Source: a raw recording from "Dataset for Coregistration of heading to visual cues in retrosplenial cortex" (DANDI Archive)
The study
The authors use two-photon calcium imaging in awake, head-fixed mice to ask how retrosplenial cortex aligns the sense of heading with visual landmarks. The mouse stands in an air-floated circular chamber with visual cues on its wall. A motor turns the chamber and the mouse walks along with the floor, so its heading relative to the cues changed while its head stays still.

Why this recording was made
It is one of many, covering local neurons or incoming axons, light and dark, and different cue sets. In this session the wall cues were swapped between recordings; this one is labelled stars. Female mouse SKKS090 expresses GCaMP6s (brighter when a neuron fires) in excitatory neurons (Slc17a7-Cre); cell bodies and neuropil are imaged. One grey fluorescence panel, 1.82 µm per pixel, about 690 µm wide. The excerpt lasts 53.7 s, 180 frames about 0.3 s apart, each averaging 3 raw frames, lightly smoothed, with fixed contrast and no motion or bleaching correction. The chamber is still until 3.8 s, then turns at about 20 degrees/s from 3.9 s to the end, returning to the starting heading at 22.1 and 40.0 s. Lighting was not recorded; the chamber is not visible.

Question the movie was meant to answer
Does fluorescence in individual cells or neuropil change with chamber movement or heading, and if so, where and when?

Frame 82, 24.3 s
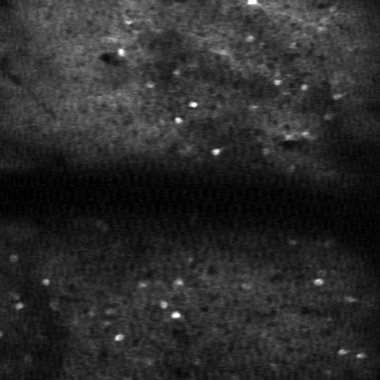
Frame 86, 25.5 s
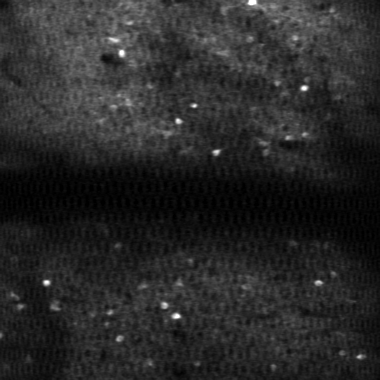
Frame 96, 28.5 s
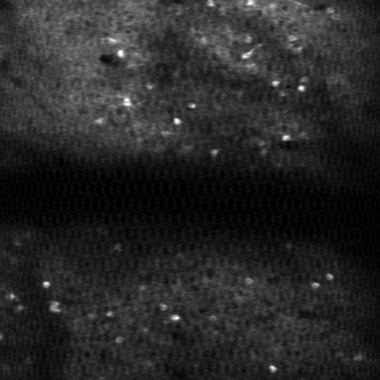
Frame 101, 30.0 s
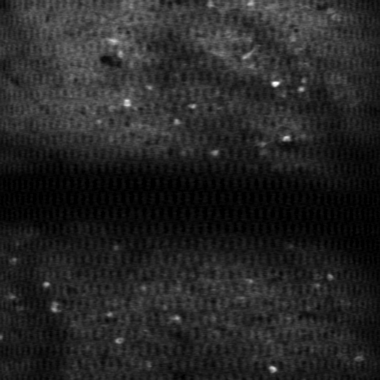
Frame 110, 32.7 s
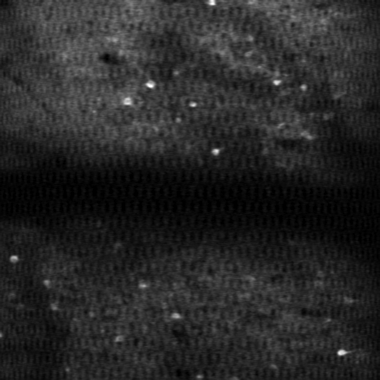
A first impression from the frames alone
A lasting change of active cells near 28.5 to 30 s that does not reverse when the tissue drifts back. Frames: several somata that had been bright for roughly 9 to 20 s (27.6 s) dim together by 29 to 30 s, and most stay weak at 32.1 to 33.6 s, after the notes place the tissue drifting back. The opening brightest soma only partly recovers. Other cells, including a two-lobed profile and a ring-shaped soma across the midline, become bright around the same time and persist. By contrast, the similar slide at 19.2 s reversed, with the opening brightest soma restored by 20.4 s. Inference: either a real switch between network states, perhaps set off by a posture or arousal change, or an axial shift that remained after the lateral position recovered. The notes treat both slides as equivalent, and this asymmetry is unexplained.

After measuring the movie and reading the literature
Active cells change around a brief brain movement
In one mouse recording, 18 of 34 bright nerve cells faded one after another and mostly stayed dim around a four-second shift of the brain tissue that then nearly reversed; more cells faded together than chance predicts, but clustered fading also occurs in the other recordings and its cause could not be tested.

Three tests that a causal claim needs could not be run: depth against a reference stack, alignment to body or pupil video, and repeats across the full recording. What follows is what is seen in one 54 s clip.

Of 34 cells bright just before 28.2 s, 18 lost more than half their signal by 32.7-36 s, and one of those later regained 70% of its level; nine cells gained. All five named cells fall to about a quarter to a half, and four of five are at or below about 30% at 45-53 s. The losses are more clustered than independent cells would give: 19 of 35 against a shuffled median of 9, p = 0.033 against the clip-wide maximum. This went against my first reading of unrelated endings, which I withdraw.

The change is nevertheless not one step. Losers cross 60% between 27.9 and 32.4 s, most gainers rise at 30.3-33.6 s, and most losers had been continuously bright only since 22.8-25.5 s. The two-lobed cell returns to near baseline; the ring cell stays on.

At the same time the tissue shifts for about four seconds, its texture stops matching and it dims, then recovers from frame 110 on. The 19 s slide has no such texture dip, so the two were never equivalent. On return, pooled signal rises from 0.48 to 0.72 and then falls to about 0.5: displacement masked part, and part was lasting.

Could the excerpt or imaging have produced it? Displacement did produce the transient part. Clipping at 255 understates losses; frame averaging and smoothing do not create lasting ones; the short excerpt prevents repeats. A residual plane offset of about a quarter is measured just after return, and losses track structural change in all six movies. Against that, the in-plane offset is small, structure similarity is ordinary at the main window length, and cells stay dim when the residual shrinks. I put it at 20%.

Clustered losses beyond shuffle also appear in four of five other movies, two of the others peaking near rotation start. Fraction lost here is only the 79th percentile of the clip, though top-cell retention is its lowest. Heading does not explain it: 13 of 145 cells align across laps, chance 12.1, in a test that detects planted tuning.

The nearest paper opened, PMC11136495, already shows cell groups changing with spontaneous behaviour, with or without z correction. The best reading, about 60%, is ordinary clustered turnover near a movement plus temporary masking; movement as the cause is untested.

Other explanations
Residual plane offset explains much of the lasting change (about 20%).
 For: displaced-minus-before projection goes from -0.23 (24-28 s) to +0.18 after return, against 1.32 displaced, roughly a quarter; at 7.8 s windows structure similarity is second lowest of 34; losses track structural change in 6 of 6 movies.
 Against: early windows span -0.23 to +0.07; offset falls to 0.06 by 48-53 s while most lost cells stay dim; full displacement masked about a third of the signal. These are uncalibrated for depth, and single cells could be more sensitive.

Coordinated network-state reset, set off by posture or arousal, beyond usual turnover (about 15%).
 For: clustering beyond independence, both hemispheres, lowest top-30 retention, 1 of 18 losers regains its level, largest transient excursion (99th percentile).
 Against: staggered over 4-6 s; change point 35.7 s; fraction lost only 79th percentile; comparable clusters elsewhere; no behaviour data.

Heading tuning (under 5%): 13 of 145 cells match best at the true heading across laps, chance 12.1. Planted tuning in 14% of cells gives 30 and in 5% gives 19, so the test can see moderate tuning.

Chance overlap of independent cells: rejected for this event, p = 0.033 to under 0.01; the event was preselected.

Bleaching: cells rise as well as fall; the paper states under 1% per minute.

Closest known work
Nearest: PMC11136495 (opened): dense two-photon imaging during spontaneous behaviour; many neurons change with walking and whisking, with qualitatively similar patterns with or without online z correction. Same: groups of cortical cells change around behaviour. Differs: behaviour measured, mesoscale, z control. Left as new here: only one more example, with lasting change across a measured tissue shift in a rotating chamber.
PMC7318612 (opened): z-shifts of several microns in behaving mice produce false intensity changes. Same confound; differs in synapses in V1, and it says larger structures change relatively little.
PMC8376248 (opened): only a small proportion of visual cortex neurons are repeatedly active from minutes to weeks. Same: turnover; differs in area and timescale.
PMC5557927 (opened): retrosplenial cells fire in sequences during movement, not stillness; differs in being position-locked.
PMC10082791 (opened): source paper; heading tuning.

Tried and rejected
- First registration failed and was rewritten; first run on other movies returned nothing and was rerun.
- Independent asynchronous turnover: my first explanation, rejected for this event by the shuffle.
- Change-point test: main exceeds its null at 35.7 s; 4 of 5 other movies exceed theirs, so not specific.
- Population scan including displaced frames (minimum about 0.42): rejected, structure dips with it.
- Loss against gap excursion: p 0.04 in main and 0.01 in one other movie, not significant in four, so a general link between transient excursions and losses is not shown.

